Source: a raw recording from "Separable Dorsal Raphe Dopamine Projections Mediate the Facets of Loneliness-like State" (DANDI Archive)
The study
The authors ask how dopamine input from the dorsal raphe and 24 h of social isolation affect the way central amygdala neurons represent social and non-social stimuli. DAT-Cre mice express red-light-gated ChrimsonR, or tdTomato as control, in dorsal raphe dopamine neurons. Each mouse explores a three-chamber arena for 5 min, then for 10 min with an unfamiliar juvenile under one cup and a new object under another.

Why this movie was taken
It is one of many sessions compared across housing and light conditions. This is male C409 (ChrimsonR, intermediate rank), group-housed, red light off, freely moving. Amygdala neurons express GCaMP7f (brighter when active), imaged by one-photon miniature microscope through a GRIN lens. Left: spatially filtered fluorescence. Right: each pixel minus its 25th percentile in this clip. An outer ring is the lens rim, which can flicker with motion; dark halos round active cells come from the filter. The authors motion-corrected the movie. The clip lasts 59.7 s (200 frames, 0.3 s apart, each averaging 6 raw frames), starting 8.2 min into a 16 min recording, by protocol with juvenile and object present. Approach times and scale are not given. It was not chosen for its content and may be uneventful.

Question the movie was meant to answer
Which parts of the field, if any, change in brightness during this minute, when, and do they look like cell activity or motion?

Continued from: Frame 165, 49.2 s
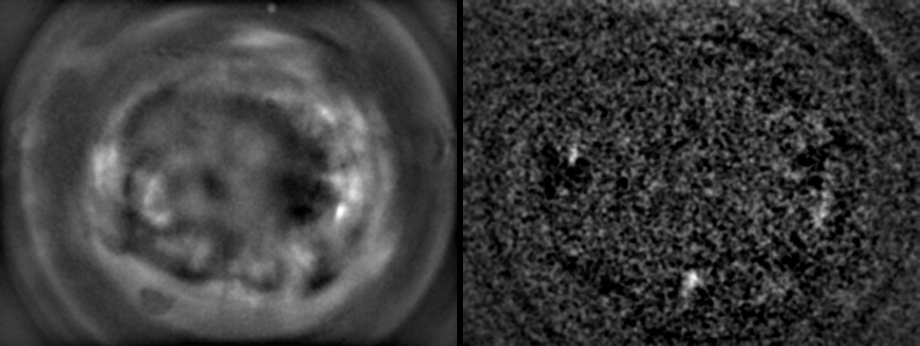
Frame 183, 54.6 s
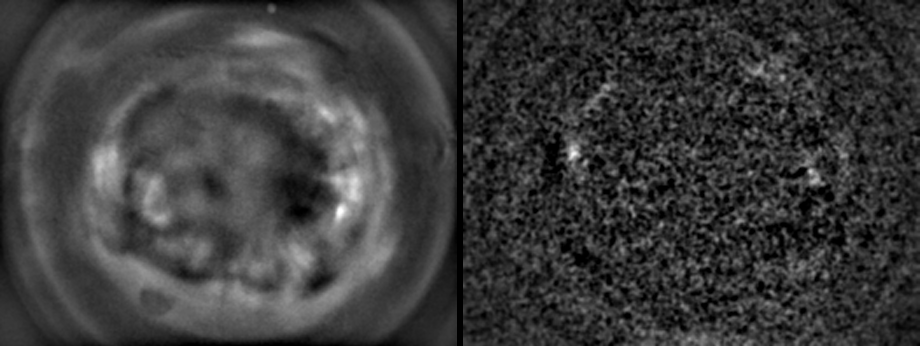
The lower-margin spot switches on and off too fast for calcium alone, which weakens the view that it is a firing neuron. It dims by 49.5 s and is lost by 50.1 s, is only diffuse at 51.0 to 51.3 s, and its site lies below baseline from 51.9 to 52.8 s. It is bright at 53.4 s, compact and brightest at 53.7 s, and wholly gone at 54.0 s. A burst could explain the rise, but GCaMP7f does not clear completely in 0.3 s. A slight movement of the spot through the focal plane could explain such a loss; firing beneath it is only possible.

Along the margin by the paired streaks, a rim-following arc grows to 53.4 s beside a dark strip, then shrinks to a spot by 54.6 s, while a strong outer-ring arc rises and then fades. Bright tissue beside dark tissue, together with the ring, suggests that the brain has been displaced and is partly returning.

Beside the darkest tissue, a speck at 50.1 s becomes adjoining patches at 51.9 s, then a single narrow one at 52.8 s that vanishes at 53.1 s, returns at 53.7 s and is weak at 54.6 s. This blinking favours a shifting edge over a persistently active cell. The centre stays near baseline.

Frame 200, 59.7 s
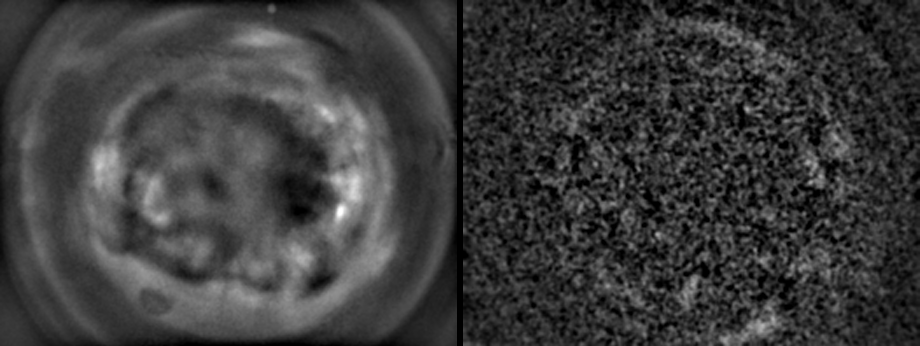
The lower-margin candidate flickers to the end without a convincing calcium transient. Its site is a dark hole at 55.5 s, partly filled by 56.4 s, faintly bright at 57.0 to 57.6 s, dark again at 57.9 s, and weakly bright from 58.8 to 59.4 s before it turns diffuse at 59.7 s. A weak burst could explain the last rise, but the drop from faintly bright to well below baseline within 0.3 s is too fast for GCaMP7f.

By the paired streaks, the spot and its adjoining dark strip fade by 57.0 s, as expected if the brain relaxes against the lens. A band then grows on the lower rim, outside the resolved cells, and an upper-rim arc joins it by 59.7 s, probably a new displacement. Beside the darkest tissue, a patch at 57.9 s is largely lost by 58.8 s.

Over the minute, the upper-lateral patch that rose at 36.0 s and decayed smoothly for several seconds gives the best evidence of firing. The upper-rim streaks near 11 and 20 s have similar time courses but less certain origin. The lower-margin spot changes most often, yet its one-frame losses make it a poor candidate on its own, and the centre shows no widespread activation.

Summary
Central amygdala neurons, mostly GABAergic, signal salient events by firing. Calcium then enters and GCaMP7f brightens quickly, fading over about a second or longer. With the red light off, any dopamine reaching them was the animal's own. At 0.0 s the tissue on both lateral margins stood well above baseline, then declined smoothly over several seconds, through calcium clearance, brain settling, or both. The brain moved clearly against the lens near 20 to 25 s and 50 to 53 s, and probably near 33 to 35 and 59.7 s. One neuron, or tight group, at the upper-lateral edge probably fired at 36.0 s: its patch rose within about 0.6 s and decayed with a time constant near 2.2 s. Thin upper-rim streaks near 11 and 20 s, and briefly near 43 and 46 s, had related time courses. The lower-margin spot brightened repeatedly, most steadily at 14 to 16.5, 26 to 28.5 and 47 to 49 s, but also vanished within 0.3 s at 6.3, 23.4 and 54.0 s, too fast for calcium. The centre stayed near baseline.

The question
The movie answers this partly. Brightness changes mainly around the margin: beside the darkest tissue, along the opposite paired streaks, at the lower-margin and upper-lateral spots and on the rims. The upper-lateral patch at 36.0 to 40 s looks most like cell activity: fast rise, smooth decay in place, almost no darkening beside it, and persistence after the outer ring had returned. The outer patch beside the darkest tissue (38 to 40 s) and the patch above the paired streaks (43 to 46 s) are possible. Motion is clearest where bright and below-baseline areas adjoin or opposite sides change with the outer ring, as at 20.1 to 21.9, 28.8 and 52.8 s. Arc shape alone does not decide, because GRIN lenses are strongly astigmatic and blur peripheral cells (PMC12048154). The lower-margin spot fits neither simple account: it switches faster than GCaMP7f while the rest of the field often changes no more than usual. Without behaviour times, no response can be assigned to the juvenile or object.

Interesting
1. The lower-margin spot is the most variable place in this session and in two others from the same mouse. In one of those it fell from near its maximum to below baseline within 0.3 s and stayed there for about eight seconds. Clear cells in a no-opsin control mouse lost at most about two-fifths of their range in 0.3 s. It may be a cell moving in and out of focus, or light gated by a nearby vessel; both are guesses. Its waveform in the raw frames, against residual motion, would test this.

2. The centre never rose clearly above baseline. Its cells may be silent, out of focus, sparsely labelled or damaged, or may fire so steadily that the 25th-percentile subtraction hides them. The lack of bright transients is fairly secure, its cause is not. Refocusing, looking at the whole session and post-mortem histology would separate these.

3. The best calcium-like event began during a brief brain shift. The animal may have fired this neuron as it moved, or the shift may have exposed a cell that then appeared to fade. I am moderately confident of firing, because the ring recovered within a second and the patch did not. Correlating such events with head acceleration, and imaging a calcium-insensitive fluorophore, would test it.

